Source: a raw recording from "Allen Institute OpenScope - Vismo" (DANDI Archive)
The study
Awake head-fixed mice on a running wheel watch moving random dots while a multiplane two-photon microscope records V1 and higher visual areas. The project asks how cortical cell types and areas process visual motion and figure-ground interactions.

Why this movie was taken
It is one excerpt of many sessions that vary dot direction, speed, density, coherence and patch size; it was not chosen for what it shows. Mouse 731327 (Pvalb-Cre;Ai162) expresses GCaMP6s in parvalbumin inhibitory interneurons; brightening reports calcium rises that follow firing. Left: V1, 261 µm deep. Right: anterolateral area AL, 151 µm deep. The planes were recorded together, 2 of 8 shown. Clip 0-49.69 s, 158 frames, about 0.32 s apart, 0.936 µm per pixel. No dots until 6.9 s, then 1 s of dots every 1.5 s (last onset 48.9 s): circular patch, background or both, directions 0, 90 or 180°, relative density 1, 6 or 9, coherence 100%. Recorded running speed is 0 throughout. Each frame averages 3 raw frames, with 1 px smoothing, blurring fast changes. Fixed contrast differs between panels, so their brightness is not comparable. Planes are motion-corrected; orientation may be rotated or mirrored. Dots are not visible in the images.

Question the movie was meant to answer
Does the calcium signal of PV cells in V1 and AL change between the pause and the dot period, in which cells and when, and does it depend on dot configuration, direction or density?

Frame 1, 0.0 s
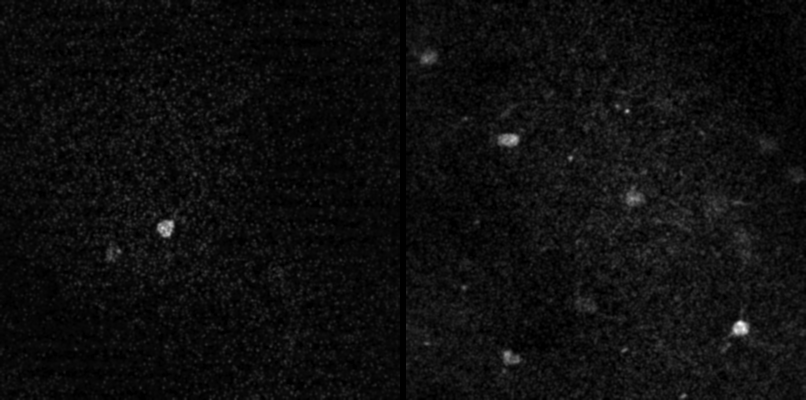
The cells in view are parvalbumin (PV) interneurons, fast-spiking inhibitory neurons, recorded in what is probably layer 2/3 of V1 and upper layer 2/3 of AL, a higher visual area that receives V1 input. In cortex generally, PV cells collect excitation from many nearby pyramidal neurons, and in some layers from thalamus, and return rapid inhibition, largely onto somata and axon initial segments. This controls the gain and timing of the local network, and their broad input usually makes them weakly direction-selective. The experiment asks whether moving dots raise or lower their activity, and whether patch, background, direction or density matters.

The mouse is now stationary and awaiting the first dots, so this is a baseline without dot drive. In V1 one soma has strong GCaMP6s fluorescence and a neighbour is much fainter; AL has several somata of unequal brightness, one with a short process, amid faint neuropil. PV cells often fire spontaneously, so the bright cells may be active already, but one frame cannot separate calcium from indicator expression or focal position. Dark areas probably hold many unlabelled pyramidal cells, plus dim PV cells. GCaMP6s decays slowly, so successive responses 1.5 s apart may merge.

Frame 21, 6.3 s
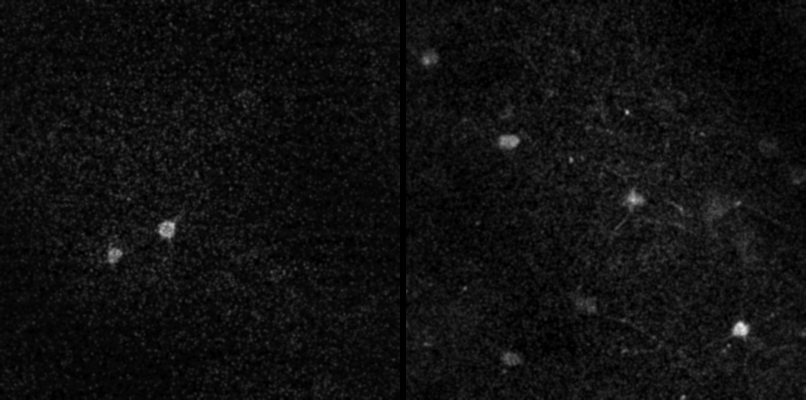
The PV network is changing before any dots appear, so none of this can be a dot response. In AL, the lower-right neuron falls to a minimum near 1.9 s and then brightens by about two-thirds by 3.2-3.5 s. The upper oval and uppermost neurons rise by roughly half over the same second or so, and a faint soma beside the oval cell appears with them. Shared excitation of neighbouring PV cells by ongoing cortical activity could do this, as is common in awake cortex. In V1, the fainter neuron climbs in steps and more than doubles by 6.3 s, while its bright neighbour dips by about a quarter around 2-3.5 s and returns.

Not every cell joins in. The lower-left AL soma fades by nearly half over about 5 s and loses its two-lobed outline, and thin processes, probably dendrites, come into view around the central soma and beside a faint lower one. Calcium spreading into dendrites could brighten them, but changed soma outlines also fit a small axial shift of the brain, which lateral motion correction cannot remove. The baseline is not flat and includes a shared AL rise, so a dot response must recur in time with the onsets.

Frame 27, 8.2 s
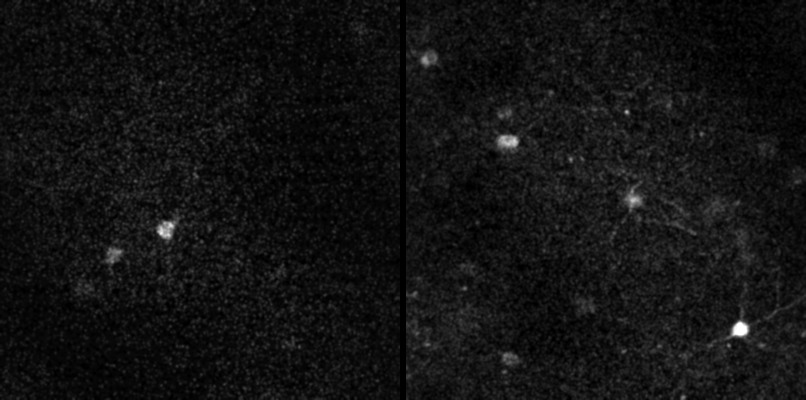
The first dots (6.9-7.9 s, background only) coincide with the start of a calcium rise in several PV neurons of both areas. In AL, the lower-right neuron steps up by about a quarter by 7.3 s, and by 8.2 s is nearly half brighter than at onset, with several dendrites standing out from its soma. The upper oval cell climbs by about half, and the uppermost and central cells brighten less. In V1, the bright neuron rises by about a third from its level at 7.0 s. Excitation from V1 and local pyramidal cells could drive all of them, with calcium accumulating across the spike train; GCaMP6s rises slowly and parvalbumin itself buffers calcium, so a gradual climb is expected.

The response is not uniform. The fainter V1 neuron loses its pre-dot brightness from about 7.0 s, and in AL the faint soma below centre dims while the lower-left one stays flat, so selective drive or some focal change is likely. Both fields also gain a faint, even glow at onset, including cell-poor tissue, which may be screen light reaching the detector rather than calcium. A similar shared AL rise occurred near 3.5 s without dots, so one trial cannot establish dot dependence.

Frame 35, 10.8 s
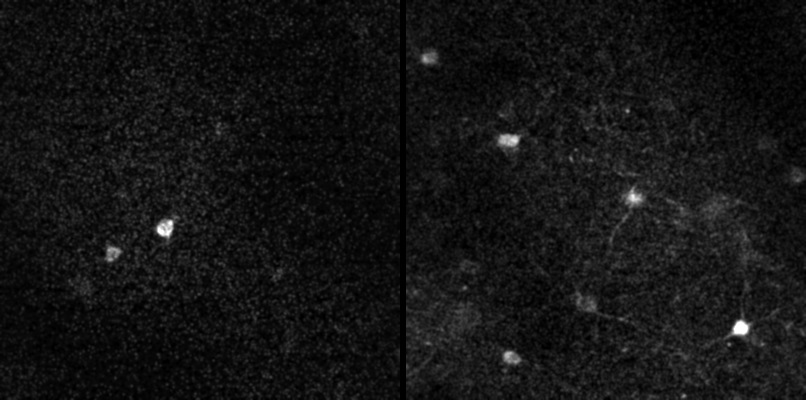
PV neurons in both areas now rise together across the second dots (8.4-9.4 s), the clearest shared response so far. In AL, the lower-right, upper oval, central and uppermost neurons all climb to local peaks between 8.9 and 9.5 s, the oval cell reaching about twice its level at the first onset. In V1, the bright neuron rises by about a quarter by 8.5-8.9 s, and falls back by 9.5 s. Excitation from local pyramidal cells, and in AL from V1 as well, would fit, with calcium from the first presentation adding to the second.

The third dots (9.9-10.9 s) recruit a partly different set. Both V1 neurons brighten by 10.8 s, by about a third in the bright one and more than half in its neighbour. In AL, the central neuron recovers, the lower-left soma nearly doubles between 9.5 and 10.8 s, and the neuron below centre regains its soma and a long dendrite, starting before the third onset. The lower-right soma stays near display saturation, which could hide small rises, while its outward dendrite fades from about 9.2 s and the faint soma beside the oval cell dims. Such exchanges suggest that focal drift is mixed with firing.

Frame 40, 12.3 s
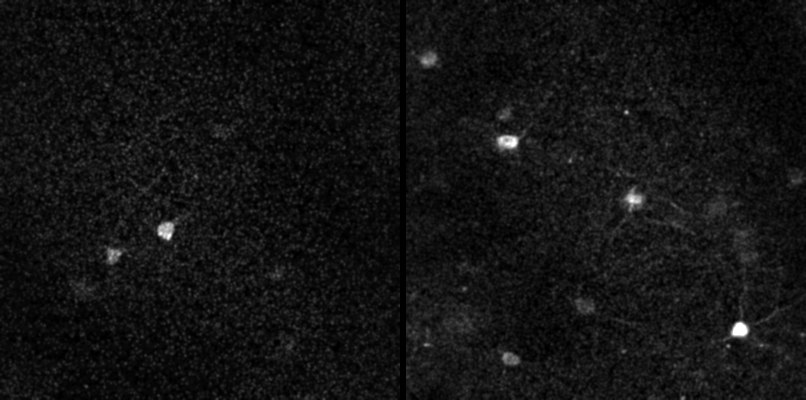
The fourth dots (11.4-12.4 s) bring a selective AL rise in a brain that is also moving. The upper oval cell brightens by about 40% from 11.4 to 12.3 s, and the uppermost soma and the faint one beside the oval cell brighten by 12.0 s. These cells also rose together before the dots and around the first two presentations, so they may share input. By 12.3 s the oval cell shows a bright rim around a darker centre, as expected when the plane crosses a nucleus that largely excludes GCaMP6s.

Other cells go the opposite way. The neuron below centre dims by about a quarter, although its soma remains visible, and its long dendrite weakens. The central cell's soma dips and recovers, while its descending dendrite stays visible but becomes straighter. The lower-right neuron's outward dendrite reappears around 11.4 s with little change in its soma. Both areas slide sideways together by about 1.5 µm in this interval, so an axial shift is likely too and could explain the altered outlines. In V1, the bright neuron dims slightly and its neighbour changes little, so these dots do not visibly excite that pair.

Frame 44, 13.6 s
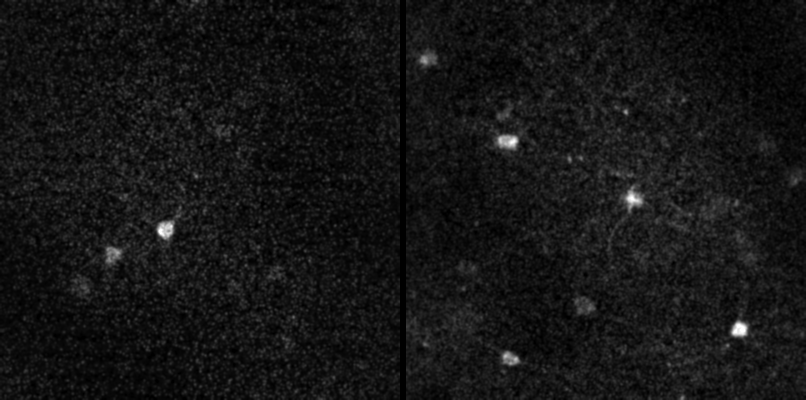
The fifth dots (12.9-13.9 s) coincide with rises in both areas, but the tissue is moving at the same time. In AL, the central neuron's soma brightens by about half between 13.0 and 13.6 s as its descending dendrite returns, and the lower-left soma brightens by a similar fraction. In V1, the bright neuron regains about a fifth from its low at 12.7 s, and its neighbour brightens from 13.3 s. Dot-driven excitation from local pyramidal cells could account for this, because calcium would rise in soma and dendrite together.

The rise is not general. The lower-right neuron's soma falls slowly, by about a sixth across the interval, and its outward dendrite nearly vanishes between 13.3 and 13.6 s, faster than the soma dims. The upper oval cell drops from its peak at 12.3 s before partly recovering, and a separate thin process is distinct only around 13.0-13.3 s. V1 and AL shift sideways together by more than 1 µm between 13.3 and 13.6 s, so a change of focal level probably contributes to the dendrite changes and perhaps to the somatic ones.

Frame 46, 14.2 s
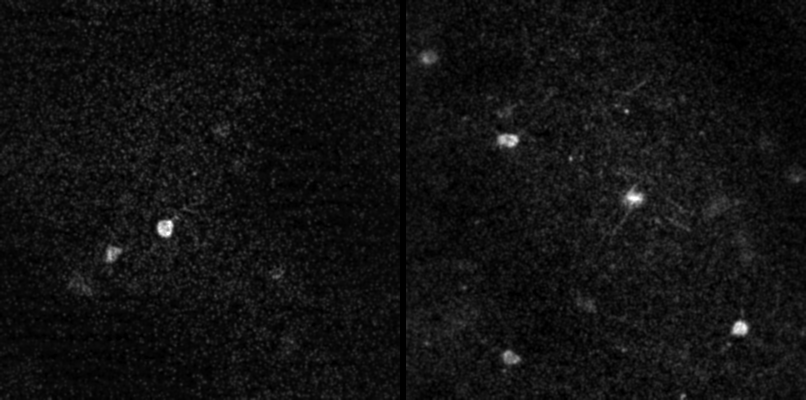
PV signals peak as the fifth dots end (13.9 s) and most have begun to fall by 14.2 s. The central and lower-left AL neurons and the faint V1 neuron are brightest at 13.9 s. At 14.2 s they are weaker, and the upper oval, uppermost and lower-right AL neurons are also dimmer. Firing that slackens at offset would fit, although one or two frames cannot define a GCaMP6s decay and the bright V1 neuron barely changes.

Which parts of the cells lie in focus is changing too. The central neuron's curved descending dendrite, still present at 13.9 s, is replaced by 14.2 s by a straighter, diagonal process, and its soma becomes broader. Calcium can brighten or dim a dendrite but cannot reroute it within 0.3 s. A separate process appears above the central cell, the soma below centre fades, and the upper oval cell shows darker interior patches, perhaps its nucleus. In V1, a thin process bending away from the bright neuron emerges. Both areas shift sideways together by about 1 µm between 13.6 and 14.2 s, so axial brain movement is likely to accompany, and could partly imitate, an offset response.

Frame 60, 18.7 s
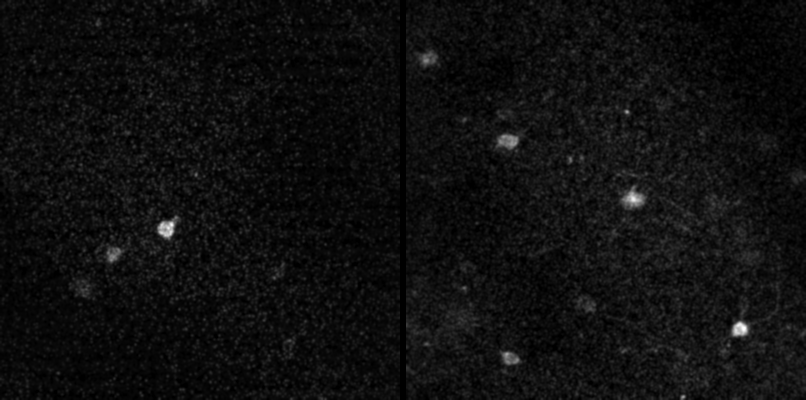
The three dot periods that follow affect PV cells differently. During the sixth (14.4-15.4 s, a sparse patch with no background) nothing is excited: the central, lower-right and upper oval AL neurons and the bright V1 neuron all continue to dim. During the seventh (15.9-16.9 s, dense background) the bright V1 neuron rises by about a fifth by 16.1 s and its neighbour by a third by 16.8 s. In AL the central neuron brightens and regains its descending dendrite by 16.5 s. During the eighth (17.4-18.4 s, patch on dense background) the lower-right AL neuron climbs by more than a third, the uppermost one also rises, and the bright V1 neuron gains about a fifth by 18.0-18.4 s before dropping at 18.7 s.

Stronger background motion recruiting more pyramidal input could explain these differences, but one trial of each cannot show it. The central neuron was already bright at 17.1 s, before the eighth onset, so its rise is not tied to one presentation. By 18.7 s its descending dendrite is gone and a short upward process remains, while the lower-right neuron shows a long, curving dendrite, so focal drift again contributes.

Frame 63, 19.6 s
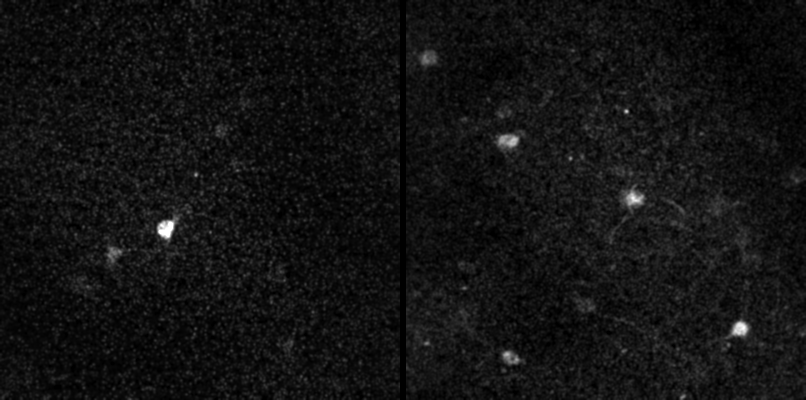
The ninth dot period (18.9-19.9 s) coincides with the largest rise so far in the bright V1 PV neuron. Its soma brightens by about 40% from 18.7 to 19.6 s, filling in much of its darker interior, while the short process stays beside it. A burst of firing driven by dot-evoked input from local pyramidal cells could do this, and the climb suits GCaMP6s. Smaller rises accompanied several earlier presentations, so this may be a strong example of an unreliable response, or a spontaneous burst that happened to coincide.

Focal drift remains a rival. The faint neighbour dims by about a third by 19.3 s before partly recovering, the dimmest soma beyond it fades slightly, and a faint new patch, possibly another soma, emerges on the opposite side by 19.6 s. In AL, the central neuron is flanked by two curved processes by 19.6 s, the outer one already partly visible at 19.3 s, while the lower-right neuron's long dendrite fades although its soma stays bright. The upper oval cell brightens by about 40% between 19.3 and 19.6 s, but the central and lower-right somata change little, so the AL response is not shared.

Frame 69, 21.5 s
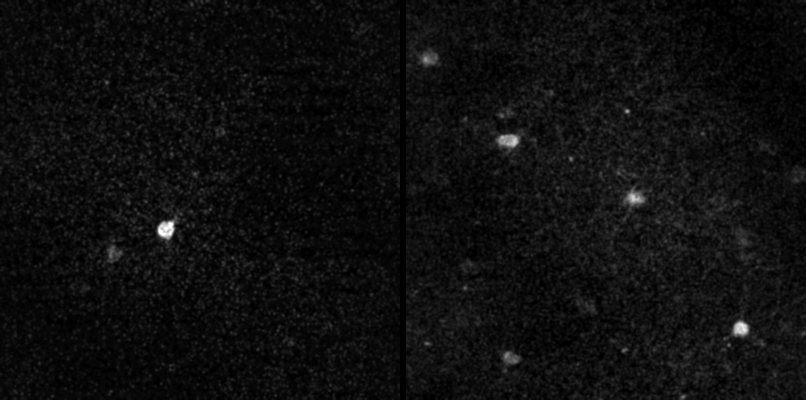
The bright V1 PV neuron now completes what looks like a calcium transient. Its soma is fullest at 19.9 s, as the ninth dots end, and stays bright through 20.3-20.6 s. It then falls by about a sixth from its peak, and its darker interior is clear by 21.5 s. A rise over about a second followed by a slower fall suits a burst of firing reported by GCaMP6s, and strengthens the calcium reading of 19.6 s. Display saturation hides the true peak, and a slow axial shift could still contribute, since the attached process changes in length and clarity. The faint neighbour shows no matching rise.

The fall continues through the tenth dot period (20.4-21.4 s), so those dots did not visibly renew the response. The two trials used equal density but different patch and background directions, so the neuron may favour one combination, or the burst may have been spontaneous.

In AL, the upper oval cell brightens by more than 40% across the tenth dots, peaking at 21.2 s together with the faint soma beside it, which fits local excitation of that pair. The central neuron keeps dimming and the lower-right one changes little, while the central cell's curved processes come and go, again suggesting focal movement.

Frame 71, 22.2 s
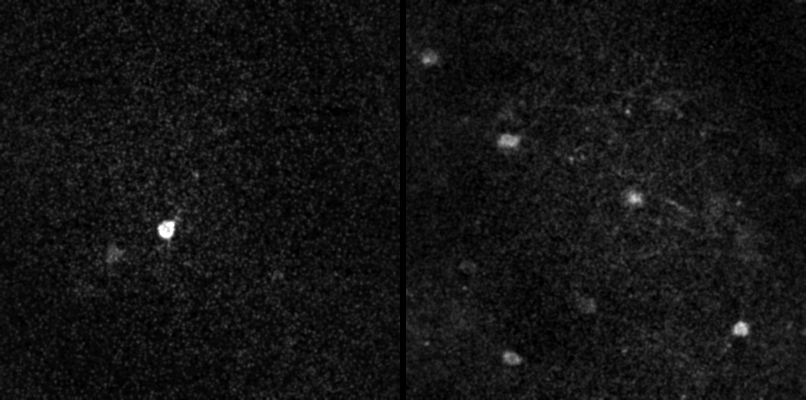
The bright V1 PV neuron starts a second calcium rise just after the eleventh dot onset (21.9 s, dense background). Its signal is unchanged from 21.5 to 21.8 s and then climbs by about a seventh by 22.2 s, when the darker interior has largely filled in. Renewed firing driven by local pyramidal or thalamic input could do this, and the timing suits visual drive better than an already running spontaneous burst, although one trial and frame averaging leave both open. Short processes on opposite sides of the soma also become clearer, which fits either calcium in proximal dendrites or an axial shift. The faint neighbour dips and recovers without a net rise. An even glow also appears across both fields, dim tissue included, and may be light from the screen, so faint processes standing out need not mean calcium.

In AL, no soma joins in. The lower-right, central and upper oval cells all dim by about a tenth or more, while a thin, straight process emerges beside the central neuron and its soma becomes rounder. If the V1 rise is dot-driven, it should decay after 22.9 s and recur under similar dot conditions.

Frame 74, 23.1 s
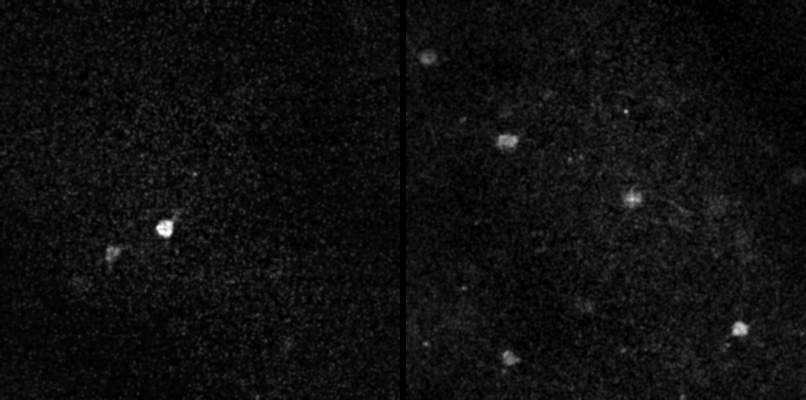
The bright V1 PV neuron begins to lose calcium while the eleventh dots are still on. Its soma is fullest at 22.2 s and falls by about a seventh by 23.1 s, with darker interior patches returning from 22.8 s, just before offset (22.9 s). The fall probably reflects firing that slackened before the dots ended, with calcium then being cleared and buffered. Adaptation or local inhibition could do that under visual drive, but so could a spontaneous burst. Display saturation hides the decline's true size.

The faint neighbour moves the other way, brightening by about 40% between 22.2 and 23.1 s as it becomes more compact and shows a short process. With one neuron dimming as the other sharpens, a small focal shift remains possible, and both areas do slide sideways slightly.

AL PV cells show no shared response. The straight process beside the central neuron fades from 22.5 s while its soma stays similarly bright, the lower-left soma brightens briefly at 22.5 s, the soma below centre dims, and the uppermost soma weakens and gains a rim, probably around its nucleus. These mixed changes favour axial movement over common visual drive.

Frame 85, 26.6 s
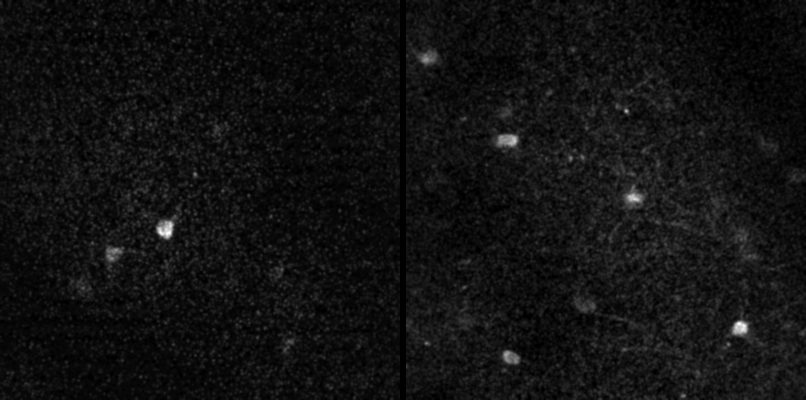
The bright V1 PV neuron keeps its calcium high without a clear response to the twelfth dots (23.4-24.4 s, a sparse patch alone). Its signal is level to 24.4 s and then rises by about a tenth to a plateau at 24.7-25.3 s, beginning in the pause before the thirteenth onset. It falls from 25.6 s, during the thirteenth dots (24.9-25.9 s), and darker patches are clear at 26.6 s. A spontaneous burst therefore fits at least as well as dot drive. Its neighbour brightens with it at 24.7-25.3 s, then fluctuates, while the faintest soma beyond becomes clearer around 26 s, leaving focal drift possible.

AL gives a stronger case for shared excitation, probably from V1 or local pyramidal input. From a low near 23.7-24.4 s, the lower-right, upper oval, central and uppermost neurons all brighten across the thirteenth, dense-background dots, each by about 40% or more by 26.0 s. The oval cell starts before onset, so the timing is not perfectly locked. The lower-left soma lags, and by 26.6 s an arching process near the central cell and a long process beside the soma below centre stand out, so axial movement may contribute.

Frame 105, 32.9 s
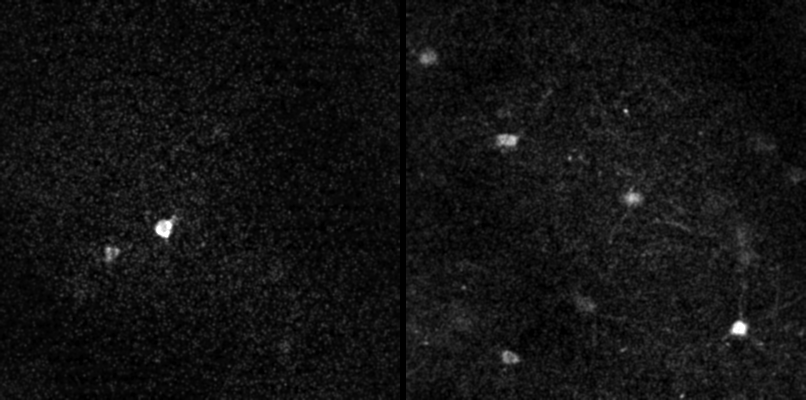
The bright V1 PV neuron goes through three calcium rises of different size over five dot periods. It climbs by about a fifth as the fifteenth dots begin (27.9 s), then falls to its lowest level of this interval at 29.1 s. It rises by about half across the sixteenth (29.4-30.4 s), declines through the seventeenth, and climbs again by nearly half between 32.0 and 32.9 s, around the eighteenth onset (32.4 s). Dot-driven firing would fit the sixteenth and eighteenth, but the fourteenth and seventeenth produce no rise. The faint neighbour brightens at nearly the same three times, which suits input shared by the pair, or focus altering both.

In AL, the lower-right neuron brightens by more than a third across the fourteenth dots (26.4-27.4 s), peaks at 27.5 s, and falls through the fifteenth. It rises again from 29.4 s and is nearly as bright by 32.6-32.9 s, when its ascending dendrite stands out. It therefore follows a slower course than the dots. The lower-left soma peaks at 32.0 s and then dims, and the central cell's descending dendrite returns without a large somatic rise, so axial movement probably persists.

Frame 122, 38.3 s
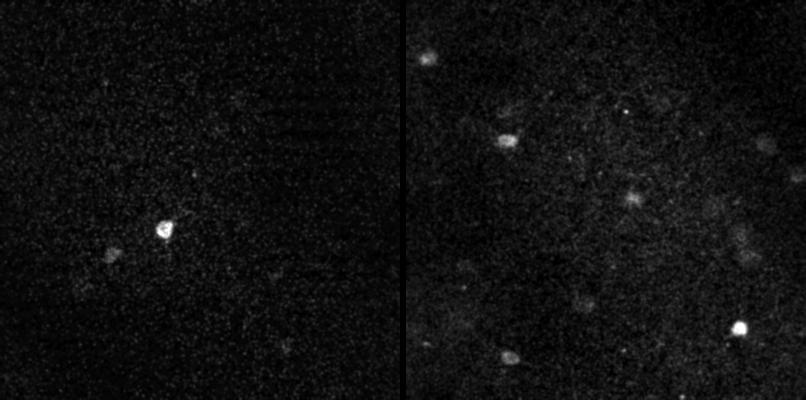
The bright V1 PV neuron shows another calcium rise that begins with one dot period and outlasts it. Its soma has dimmed by 34.2 s, gains about a seventh by 34.5 s, during the nineteenth dots (33.9-34.9 s), and is fullest at 35.4 s, as the twentieth begin. It falls by almost a third by 36.7 s, so the twentieth presentation did not sustain it. Slow summation of dot-driven input is possible, but spontaneous firing fits as well. Its neighbour dims over the same rise, so the pair is not driven together here.

In AL, the lower-right neuron climbs slowly to a peak at 36.4 s, with dendrites standing out at 34.8 and 36.4 s, near the ends of two dot periods. The upper oval cell brightens by about 40% by 36.4 s, during the twentieth dots. Accumulating dot-driven calcium would suit both. Yet both fall across the twenty-first dots (36.9-37.9 s), together with the central neuron, so the pattern does not repeat. By 38.3 s dendrites have faded while faint somata at the plane's edge are clearer and the uppermost cell is unchanged. Falling firing and axial movement may both be involved.

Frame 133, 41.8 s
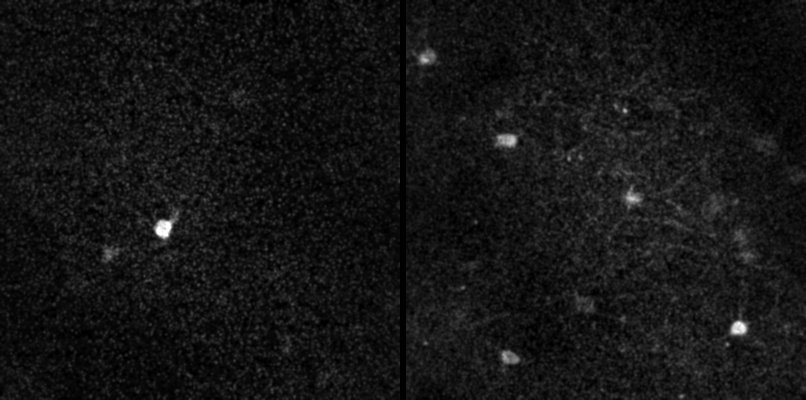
AL PV cells rise modestly together around the twenty-second dots (38.4-39.4 s). The lower-right neuron's soma and proximal dendrites strengthen by 38.9 s and are fullest at 39.6 s, about a fifth above their level at 38.6 s, with saturation limiting the reading. The uppermost neuron brightens by more than a third at 38.9 s, the lower-left one more weakly, and the bright V1 neuron gains about a seventh. Dot-driven excitation would fit, but the central AL neuron dims throughout, and the twenty-third dots (39.9-40.9 s, a patch alone) do not renew the rise. The lower-right soma shows dark interior patches by 41.1 s and a distinct darker centre at 41.8 s, either as calcium is cleared or as the plane crosses its nucleus.

The central neuron instead doubles between 40.2 and 40.8 s, late in the patch period, and its fine processes are clearest at 41.8 s. A short descending process at 39.6 s has given way to an upward one, so focal movement is likely, perhaps with firing. In V1, the bright neuron climbs by about a fifth by 41.8 s, 0.4 s into the twenty-fourth dots, while its neighbour stays weak.

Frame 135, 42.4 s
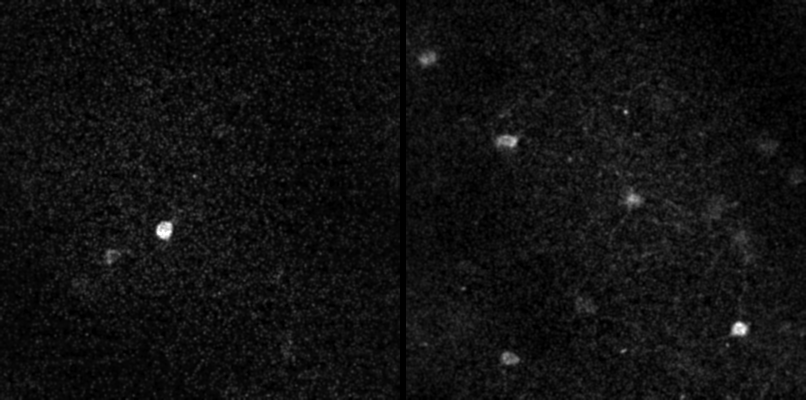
The bright V1 PV neuron peaks during the twenty-fourth dots and starts to dim as they end (42.4 s). Its soma is fullest at 42.1 s, and faint interior patches return by 42.4 s. A brief burst of dot-driven firing could do this, but the attached process fades steadily from 41.8 s while the soma is still full. That order suggests the process is leaving the focal plane. Meanwhile the neighbour changes from a diffuse patch into a partial rim around a darker centre, probably its nucleus, so part of the V1 change is probably axial movement.

AL shifts at the same time. The fine processes around the central neuron fade, and its upward process gives way to a descending one by 42.4 s, the reverse of the exchange seen by 41.8 s. The upper oval cell regains its rim, and the lower-right soma shows no renewed rise. These changes suggest that both planes moved slightly, with no shared PV response to these dots.

